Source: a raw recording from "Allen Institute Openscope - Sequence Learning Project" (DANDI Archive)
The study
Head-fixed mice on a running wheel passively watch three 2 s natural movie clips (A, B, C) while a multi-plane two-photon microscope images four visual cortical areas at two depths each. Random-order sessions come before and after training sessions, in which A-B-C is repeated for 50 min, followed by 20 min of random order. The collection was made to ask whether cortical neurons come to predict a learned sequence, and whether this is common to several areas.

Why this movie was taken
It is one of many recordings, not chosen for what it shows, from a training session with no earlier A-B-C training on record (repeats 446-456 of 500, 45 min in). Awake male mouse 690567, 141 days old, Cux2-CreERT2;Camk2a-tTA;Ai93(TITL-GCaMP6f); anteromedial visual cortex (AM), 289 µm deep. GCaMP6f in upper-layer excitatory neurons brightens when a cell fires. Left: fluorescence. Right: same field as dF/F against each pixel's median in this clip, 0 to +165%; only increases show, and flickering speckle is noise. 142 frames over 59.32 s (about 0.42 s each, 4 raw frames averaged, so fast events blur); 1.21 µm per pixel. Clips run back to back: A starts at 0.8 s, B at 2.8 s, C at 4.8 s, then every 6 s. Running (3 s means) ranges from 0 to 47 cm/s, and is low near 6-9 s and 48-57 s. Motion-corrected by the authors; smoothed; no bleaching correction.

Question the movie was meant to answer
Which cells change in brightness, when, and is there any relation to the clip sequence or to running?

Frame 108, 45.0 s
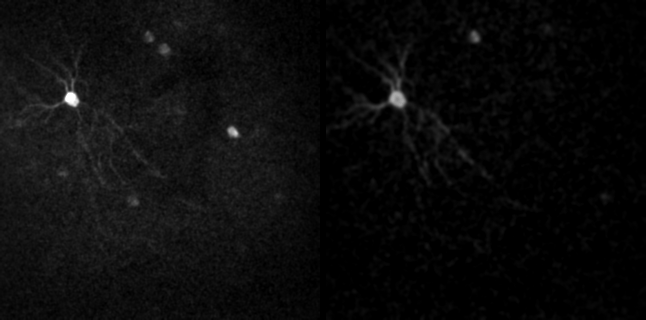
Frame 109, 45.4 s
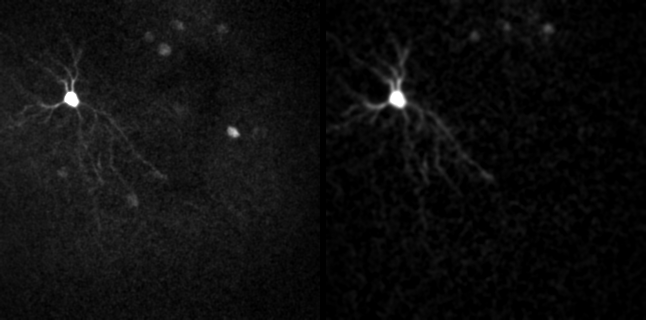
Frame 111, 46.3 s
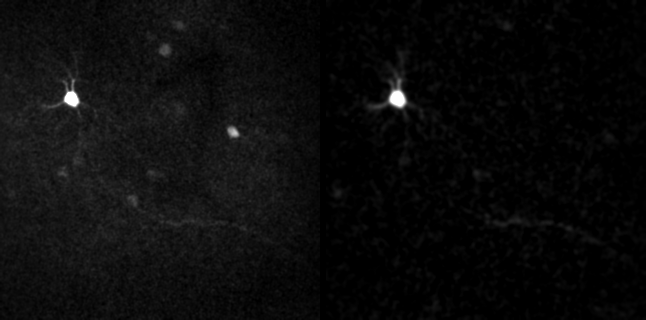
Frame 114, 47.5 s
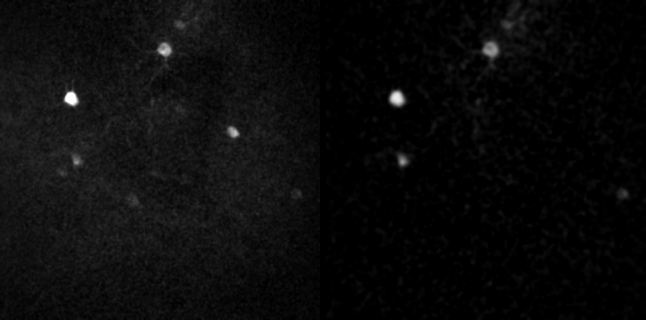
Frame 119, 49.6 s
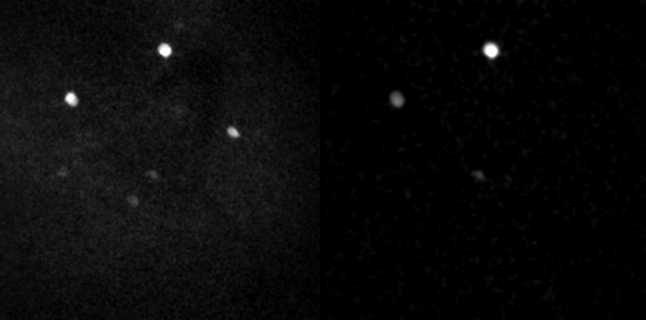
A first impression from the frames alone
Somata brighten as a ring but fade as a filled disc: slow nuclear entry and retention of the calcium signal. Seen: each soma first appears as a ring with a weaker centre (45.0, 47.5 and 53.9 s) and is filled by the next time shown. When it later falls back below the display ceiling to a similar grey level, it still looks like a filled disc (first neuron 48.8-50.5 s; upper neuron 50.5 and 59.3 s; second neuron 58.5-59.3 s). Display saturation cannot explain a filled centre at a non-saturated level. Inference: dF/F divides by each pixel's own baseline, so simple sensor exclusion predicts a ring both rising and falling. Rise-fall asymmetry instead suggests that the nuclear signal lags the cytoplasm and outlasts it. Known: calcium diffuses into nuclei and clears slowly there, and nuclear sensor is associated with slow transients. This revises the notes' explanation (exclusion, then saturation) and could account for somata staying bright for seconds after dendrites empty.

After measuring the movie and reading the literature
Bursting neurons fill from rim to core
In three of three strongly bursting neurons in an awake mouse, the calcium signal was weaker in the core of the cell body than around it at first, and became relatively stronger in the core as the burst faded; whether that core is the nucleus was not tested.

The decisive tests of a nuclear cause need a nuclear marker and full-rate, unsmoothed data, and could not be run. What is seen is narrower. Three neurons in area AM fired exceptionally strong bursts. In 3 of 3, the soma is a ring with a weaker interior on its first bright frame and a filled disc at similar brightness seconds later. Core/annulus dF/F is 0.89-1.06 on the rise and 1.23-1.43 on the unclipped fall frames compared, with the core set at the geometric centre; placing it on the dip gives the same direction.

Processing could contribute: frames average four raw frames, are smoothed, and clip. Clipping hides the peak, and a first frame that mixes rest with peak could imitate a ring. Two checks oppose that as the whole cause. In the upper neuron's never-clipped pixels, deep/edge is 1.04 rising and 1.27 falling at the same edge level, in a rising frame that follows an already-lit one; only 9 deep pixels qualify. Three smaller rises in the first neuron, whose averaged frames stay below the ceiling, lean the same way. A fixed per-pixel baseline cannot differ between rise and fall. Excerpting matters little to the shape but limits the sample: one clip, one mouse. Focus shift is excluded by a ring and a disc in one frame, and by a stable silent neighbour.

So the core probably lags the rim by up to one display frame and is relatively stronger later. Calling it the nucleus is inference. The resting soma is filled with an off-centre bright patch, and the late disc is about 15 µm wide. Entry and clearance through the cell surface would also fill and empty from outside in. Nuclear retention as the reason that somata outlast dendrites is not shown: the first neuron's dendrites fall to 4% by frame 113 while its core is 36% up at frame 124, but core and annulus decay times barely differ and once reverse. Continued firing is not excluded.

Generality is not established. Of 7 weaker cells in this movie about 1 clearly and 2 slightly agree, and 2 go the other way. In other movies, 3 of 5 lean the same way on one test, but the stricter test pools to 58% of 53 events, p=0.10; bursts this large would be clipped there.

The record is silent and no paper was found. Nuclear calcium delay of this size is published in cultured hippocampal neurons, against an uncaging study that found no envelope delay. What is left as new is three cases in awake cortex.

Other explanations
1. Filling and clearance through the cell surface, with no special role for the nuclear envelope. Predicts ring first, disc later and a shrinking disc; cannot be separated from nuclear lag here. About 0.3. 
2. Four-frame averaging plus a fixed, level-dependent core/rim ratio: the first frame would mix rest with a peak. Against: upper-neuron frame 115 follows an already-lit frame 114, yet deep/edge is 1.04 against 1.27 at the same level on the fall; smaller rises with unclipped frame averages show the same. For: deep/edge is flat at 1.03-1.05 through frames 114-116, as mixing would give, and few deep pixels are usable. About 0.08. 
3. Dendrites and neuropil add light to the outer rim on the rise. Probably contributes to the annulus (rise/fall up to 1.7-2.5 at outermost pixels); does not by itself make an interior dip. 
4. Focus or sideways shift: opposed by the same-frame ring and disc, the silent-cell control and registration. <0.03. 
5. Display saturation or sensor exclusion alone: opposed by discs below ceiling and by a resting core 1.3-1.5 times the annulus. <0.03. 
6. Continued firing may explain seconds-long soma brightness; not excluded.

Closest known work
PMC9795003 (opened by passage) is nearest: cultured hippocampal neurons, Fura-2; calcium rises first in dendrites, then sub-membrane, centre and last nucleus, flux peaking about 0.6 s in the nucleus against 0.2 s. Same: order and timescale. Differs: culture, dye, electrical stimulation. Left as new: only that a core-rim lag of this kind is visible in 3 spontaneous bursts in awake cortex, with routine GCaMP6f imaging. 
PMC1950097 (opened by passage): cultured hippocampal neurons; no measurable delay across the nuclear envelope after uncaging; virtually synchronous burst transients, sampled at 0.6 Hz, too slow to see 0.4 s. 
PMC9699699 (opened by passage): mouse cortex in vivo; GCaMP6m neurons (total or nucleus-filled) beyond the optimal window have broader, slower transients. No rim-versus-core comparison in the passages read. 
PMC2262942 (opened, keyword 'nucle' not found). PMC8060029 (abstract only): spikes versus GCaMP6 signal in V1, not subcellular.

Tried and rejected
Rejected as causes: shared focus or sideways shift; display saturation as source of the disc; choosing the core on the dip (repeated at the geometric centre). 
Against my reading: in 7 weaker cells of the main movie, the first bright frame has a clearly lower core/annulus ratio than the next frames in only about 1 (160,76: 1.50 then 1.71, 1.74); 122,19 and 174,152 lean slightly that way; 124,134 and 34,148 go the opposite way, 119,9 and 74,45 show no consistent change. Pooled fluorescence test in other movies not significant, and lag does not scale with event amplitude (rho 0.12, p=0.35). 2 of 5 movies show nothing. Core-specific decay inconclusive. 
Not usable: fluorescence-panel core for the first and second bright neurons, clipped at 67% and 55% dF/F.

